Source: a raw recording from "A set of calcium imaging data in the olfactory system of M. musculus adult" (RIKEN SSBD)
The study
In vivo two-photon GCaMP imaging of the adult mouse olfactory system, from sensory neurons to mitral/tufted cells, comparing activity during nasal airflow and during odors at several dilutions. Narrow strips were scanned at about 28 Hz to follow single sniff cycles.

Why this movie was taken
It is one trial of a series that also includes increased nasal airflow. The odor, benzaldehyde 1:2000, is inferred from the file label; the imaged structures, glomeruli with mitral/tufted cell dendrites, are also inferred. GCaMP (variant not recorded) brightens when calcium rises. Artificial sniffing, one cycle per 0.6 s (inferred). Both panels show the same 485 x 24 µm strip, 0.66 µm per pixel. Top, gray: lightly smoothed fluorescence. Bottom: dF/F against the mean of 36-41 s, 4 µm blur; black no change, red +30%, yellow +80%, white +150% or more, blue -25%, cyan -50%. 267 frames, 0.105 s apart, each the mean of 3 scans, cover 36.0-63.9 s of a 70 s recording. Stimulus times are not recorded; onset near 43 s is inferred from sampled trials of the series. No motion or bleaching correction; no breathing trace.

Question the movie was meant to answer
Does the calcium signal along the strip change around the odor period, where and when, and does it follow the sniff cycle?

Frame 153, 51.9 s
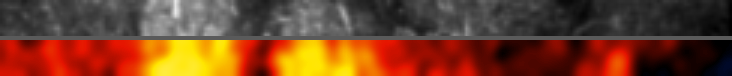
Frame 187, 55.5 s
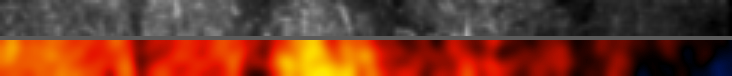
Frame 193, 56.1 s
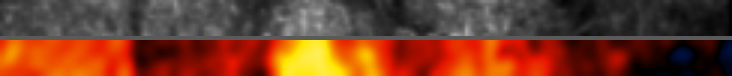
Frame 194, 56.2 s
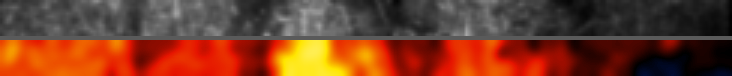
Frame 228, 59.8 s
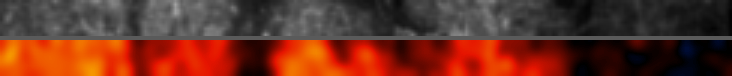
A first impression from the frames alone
A late, almost unpulsed activation grows through the second half of the response and outlasts the probable odor. Frames: the dim region is only weakly raised early in the odor, then steps up from about 25% to 40% near 52 s. It holds around 45-55% and ends at 60-65%, the highest in the strip, about 8 s after the probable odor end. It has almost no 0.6 s pulse, while the adjacent first glomerulus pulses strongly and then falls to baseline across a sharp border. Local hot spots recur at the same places from about 55 s on, and fine processes become easier to see, so the rise has structure and is not a uniform haze. Inference: this may be a slow, tonic odor response such as late recruitment, release from inhibition or persistent activity in tufts or periglomerular dendrites. It starts before the probable odor end, so an odor-off response alone does not explain it. A slow change of focus bringing brighter neuropil into the plane is the main competing explanation, and the low baseline makes the percentage uncertain.

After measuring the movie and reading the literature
A smell response that grows late and lingers
In a single recording of a mouse's smell center, a dim patch beside the most strongly responding cluster brightened slowly during and after the probable odor period while the strong neighbor faded; the cause is untested, and similar slow responses have been published.

First the limits: this is one region in one odor trial. No repeat, blank, second channel or stimulus trace was available, so no cause could be tested.

Glomeruli are the input stations of the olfactory bulb. Here the first strong one (G1) responds at about 43.8 s, pulses with each artificial sniff, and fades. The finding concerns the dim area to its left.

The late rise is in the pixels. After a plateau near 0.3 the area climbs through 0.40 at 51-52 s and 0.74 at 53-55 s to 1.03 at the end. All 15 of 15 blocks rise between 47-51 and 53-56 s; in the airflow-only trial of the same strip none of 15 does. Growth after 56 s is less uniform: 14 of 15 blocks, 9 clearly, weakest beside G1. The onset is a slow climb, not a clean step.

'Unpulsed' needs narrowing. A small sniff pulse is present until about 57 s (3.4% of mean at 52.5-56 s). Afterwards none is detected (1.2%, noise 2.0%, 0 of 5 sub-blocks), but a 2% pulse could be missed, and the airflow trial also drops to 1.1% then. The missing late pulse is therefore not shown to be special to odor.

Focus drift was the main artefact. Lateral shift is largest at 51-55 s, nearly gone when the area is brightest, and when simulated changes brightness by under 1%. Relative contrast is stable, and G1 and the right end regain their texture. The area's own texture does not (r 0.79), so a local axial shift remains possible. Averaging and cropping cannot create a rise over ten seconds, though they hide its end.

I infer a slow odor response of another glomerulus. Odor end near 56 s is inferred from falls at 55.8 s (airflow trial) and 56.35 s (second glomerulus), so most of the rise precedes it. Release from inhibition by G1 is possible: the two move oppositely until 56 s (r -0.97) but together at 56-59 s (+0.74).

The literature makes this ordinary in kind. PMC8059884 describes facilitating, prolonged and tonic mitral/tufted responses, with weak glomeruli recruited slowly while strong ones adapt, and traces much of this to input. What remains is the longer time scale, in one trial. The likely source paper (Iwata et al. 2017) could not be read; its Fig. 4E-G and S3H may plot these data.

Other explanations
1. Release from inhibition by G1: ~15-20%. For: slow traces anticorrelated, -0.88 (46-51.5 s) and -0.97 (51-56 s). Against: +0.74 at 56-59 s, and opposite trends correlate anyway. Untested causally.
2. Persistent bulb-circuit activity without continuing input: ~10-15%. For: high level without detectable pulse after 57 s. Against: the airflow trial also loses its pulse then (1.1% of mean), so the loss may reflect the return of airflow to its low level, not an odor state; G1 and G4 still pulse in the odor trial, so input continues somewhere.
3. Local axial focus or tissue change: ~10-15%. For: texture r 0.75-0.79; no reference channel. Against: lateral drift recovers, other regions recover, airflow trial flat, contrast stable.
4. Light from G1: <3% for the late rise, since G1 falls meanwhile; may add to the early plateau.
5. Odor-off response alone: <5%; the rise from 0.40 to ~0.8 comes before 56 s. Depends on the inferred odor end.

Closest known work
Nearest: PMC8059884 (opened), mouse mitral/tufted glutamate and calcium imaging, artificial inhalation and awake. Same: slow 'facilitating' rises; 'prolonged increases that returned slowly to baseline after odorant offset'; more tonic signal with repeated inhalation at raised concentration; strong glomeruli adapt while weakly responsive ones show 'slowly-increasing responses'; tonic and sniff-coupled glomeruli for the same odorant (awake). Calcium followed glutamate (r 0.87-0.90), favouring input. Left as new: only the time scale, i.e. growth past the probable end of a ~12 s stimulus, in one trial; not found in the passages read (their odors lasted 2-4 s).
PMC3578271 (opened): OFF responses in juxtaglomerular cells and 2% of responding glomerular regions. Differs: transient and after offset.
PMC6597857 (opened): prolonged mitral excitation, often longer than the 4 s between sniffs. Differs: single-inhalation scale.
PMC6768483 (opened): slower and faster glomerular regions in sensory input. Differs: onset times, not late growth.
PMC4585128 (abstract opening only): habituation after 30 s odor, like G1's fall, not the rise.

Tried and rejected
Sharp step at 52 s: not required; onset interval wide. 'Almost no pulse' throughout: wrong before ~57 s. Tonic state specific to odor: weakened, since the airflow trial also falls to 1.1% after 57 s. Sole cause G1 disinhibition: sign reverses at 56-59 s. Lateral drift: simulated, under 1%. Late image as the plane of the airflow trial: not supported, late odor resembles the odor baseline (r 0.82) more than the airflow baseline (0.60). Uniform haze: contrast stable, although the rise has a large additive part (intercept 0.06-0.08 on a base of 0.13), so it is partly diffuse.
Projection, averaging, excerpting: 3-scan averaging and smoothing (0.105 s, 4 um) cannot create a rise over 10 s but may shrink pulses; airflow pulses at the same place survive it (5.2%). The 36-41 s reference is flat, and the gray panel, which uses no reference, shows the rise. Gamma and offset alter its size, not its direction. The 36.0-63.9 s excerpt hides the end. No duplicate frames in the odor movie. Display brightness in the airflow trial is about twice that in the odor trial, so only within-trial ratios were compared. A check failed; a check was refused.

